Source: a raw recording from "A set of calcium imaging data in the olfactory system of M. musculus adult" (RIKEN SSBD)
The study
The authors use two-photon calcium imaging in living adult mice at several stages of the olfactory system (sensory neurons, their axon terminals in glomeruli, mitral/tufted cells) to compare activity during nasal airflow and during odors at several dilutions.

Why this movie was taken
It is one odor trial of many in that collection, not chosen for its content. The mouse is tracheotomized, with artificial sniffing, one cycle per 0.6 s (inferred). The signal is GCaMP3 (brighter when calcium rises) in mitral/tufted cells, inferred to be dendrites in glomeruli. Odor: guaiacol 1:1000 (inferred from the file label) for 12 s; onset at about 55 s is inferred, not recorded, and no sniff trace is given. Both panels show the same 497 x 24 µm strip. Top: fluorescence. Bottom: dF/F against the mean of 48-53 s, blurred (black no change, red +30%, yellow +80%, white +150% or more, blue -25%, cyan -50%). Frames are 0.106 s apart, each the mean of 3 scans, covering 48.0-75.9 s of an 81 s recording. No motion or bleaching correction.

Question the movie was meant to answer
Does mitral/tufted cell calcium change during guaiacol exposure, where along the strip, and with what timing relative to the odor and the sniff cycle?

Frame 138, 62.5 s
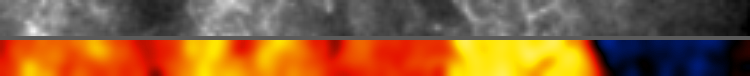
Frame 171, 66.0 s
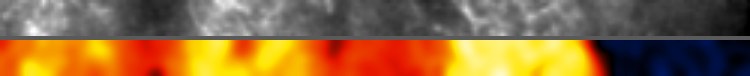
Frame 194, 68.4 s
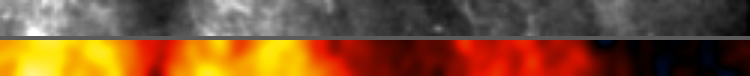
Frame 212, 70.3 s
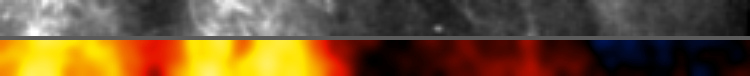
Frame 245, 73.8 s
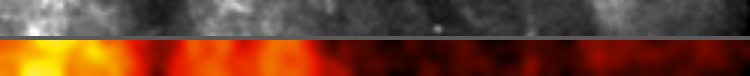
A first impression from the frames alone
Near-end tufts gain calcium just as the strong responders lose it. Seen: the near-end compartment holds about 50-55% late in the odor, then jumps to about 80% between 67.1 and 67.9 s while the mid-strip tufts drop to 31% and the stretch beyond the gap falls too. It stays above 60% for seconds. Inference: the opposite signs at one moment suggest that this glomerulus was held down by the strong responders, or that its sensory neurons respond better at falling concentration. The upstroke starts before the mid-strip rebound, so the two late excitations may not share one trigger.

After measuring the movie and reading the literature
A smell-processing unit brightens when odor stops
In a mouse's olfactory bulb, one patch of output-cell dendrites slowly brightens during a 12-second odor and then steps up by about a third of its resting brightness just as strongly responding neighbours collapse, in 4 of 4 repeats of the same trial at one place.

The tests that would settle the cause, weaker odor and sensory terminals in the same glomerulus, are not in the files. What can be settled is whether the event is real, and it is, in 4 of 4 repeats of one trial type at one place.

Mitral and tufted cells pool input from one receptor type in a glomerulus and also inhibit cells of others. The first reader saw one patch gain calcium as strong neighbours lost it at odor offset. In the four trials the patch moves from dF/F 0.94-1.06 late in the odor to 1.29-1.41 just after. Every near pixel rises and the image shifts by 0.1 px or less. All frames from 12.3 to 15 s lie above the highest late-odor frame, and removing possible scattered light enlarges the step. Size alone is not enough: on the earlier ramp the same wide-window measure gives steps just as large. What marks offset is abruptness, 3.5 to 6.3 SD over about 0.6 s. The neighbours lose their rhythm within one or two frames of it, too close to order.

The picture needs amending. The patch ramps from 0.25 to about 1.0 during the odor rather than being held flat. The far end rises after offset; its blue frames are sniff troughs. Strong responder A itself recovers to about 1.4-1.5.

The stills could not show the sniff rhythm. Late in the odor the patch beats at the 0.6 s sniff period in opposition to A and B, in 4 of 4 trials. So part of the jump is a trough that never comes at the first odor-free sniff; the rest is a lasting gain.

This fits suppression during strong odor and release afterwards. Who suppresses is untested, and several measurements speak against a simple lateral account. The middle patch is equally opposed yet falls. Slow anticorrelation with A and B does not survive differencing (-0.35, +0.60). The opposed beat is almost absent in the first 4 s. The patch stays high while A is high again. Receptor neurons that respond poorly to strong odor and better to fading odor explain the same facts. I put the two at 40% each.

OFF responses opposite to ON responses are already published for mouse mitral/tufted glomeruli (PMC13066794), and rare OFF glomeruli were counted in 2013 (PMC3578271). Glutamate imaging found little sign of lateral suppression (PMC8059884). This is a clean, repeatable case of a known kind. The source paper could not be read.

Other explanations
(a) Sensory-neuron origin (40%): sensitive receptor neurons are adapted or in depolarization block at 1:1000 and respond better as concentration falls. FOR: A dips and then rebounds to about 1.4-1.5 with its sniff phase moved from about 148 to 15 deg (4/4), so a late post-odor excitation is not special to a weak responder; near stays above 1.0 for about 7 s, far longer than B's decay, as lingering odor would give; near stays high while A is high again. AGAINST: nothing decisive; antiphase could come from block at each inhalation. The slow ramp at nominally constant odor needs adaptation under either view. Untested.
(b) Both together (about 15%).
(c) Intrinsic rebound or centrifugal feedback (about 4%): a pure rebound fits poorly, because the patch is well above baseline when the step comes.
(d) Artefact (about 1%). Motion, scatter, saturation and repeated frames are excluded. Averaging 3 scans into 0.106 s frames and trial averaging blur timing but cannot create a step seen in single trials; the strip is one optical section of 24 um width, so activity outside it is unseen. Undoing gamma and an unknown detector offset scale dF/F but not its sign.
(e) General post-odor change at the valve or recovery of airflow responses: the far end's sniff amplitude is 0.18 before odor, 0.13 late in odor, 0.27 after. It may contribute to near.

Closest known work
NEAREST: PMC13066794 (passages opened): two-photon GCaMP6f of mouse mitral/tufted glomeruli; ON and OFF response vectors are anticorrelated, OFF activity persists for seconds, and sensory inhibition alone is called unlikely to be the sole cause. Same: glomerulus-level OFF excitation opposite to ON responders, lasting seconds. Differs: 5 s odors; in the passages read I saw no sniff-phase analysis and no slow ramp ending in a step. Left as new: only the combination in one glomerulus of a ramp, sniff-by-sniff antiphase to two strong neighbours and an offset step.
PMC3578271 (passages opened): OFF responses in 3% of responding juxtaglomerular cells and 2% of responding glomerular regions; rebound firing in 4 of 7 inhibited neurons. Differs: bulk dyes, 2 s pulses, mostly juxtaglomerular cells.
PMC11908152 (passages opened): nearly half of mitral/tufted glomeruli are non-monotonic in concentration, attributed to inhibition; offset not seen in the passages read.
PMC12236928 (passages opened): mitral/tufted cells of late-activated glomeruli are suppressed by early-activated ones within a sniff; fits the antiphase, not about offset.
PMC6397952 (passages opened): mitral/tufted spikes selective for concentration decrements.
PMC8059884 (passages opened): suppressive calcium nearly always matched in glutamate input, little evidence for lateral suppression; favours rival (a).
PMC8127944 (passages opened): cites excitatory rebound in tufted cells after inhibition.

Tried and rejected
First timing script failed on a syntax error and was rerun. Wide-window step size as evidence of an offset event: rejected, as pseudo-offsets on the ramp give equal sizes; abruptness used instead. Motion, saturation, scatter and repeated frames rejected as causes. 'Near leads or lags the collapse': not resolved. 'Far end falls at offset': rejected, sniff trough. Slow anticorrelation as proof of coupling: rejected. Antiphase as predictor of the jump: rejected by the mid patch. Not runnable: dilution series, sensory terminals, GABA block, measured stimulus trace, no-odor control. No searches were left for a last query on offset rebound in sensory terminals.

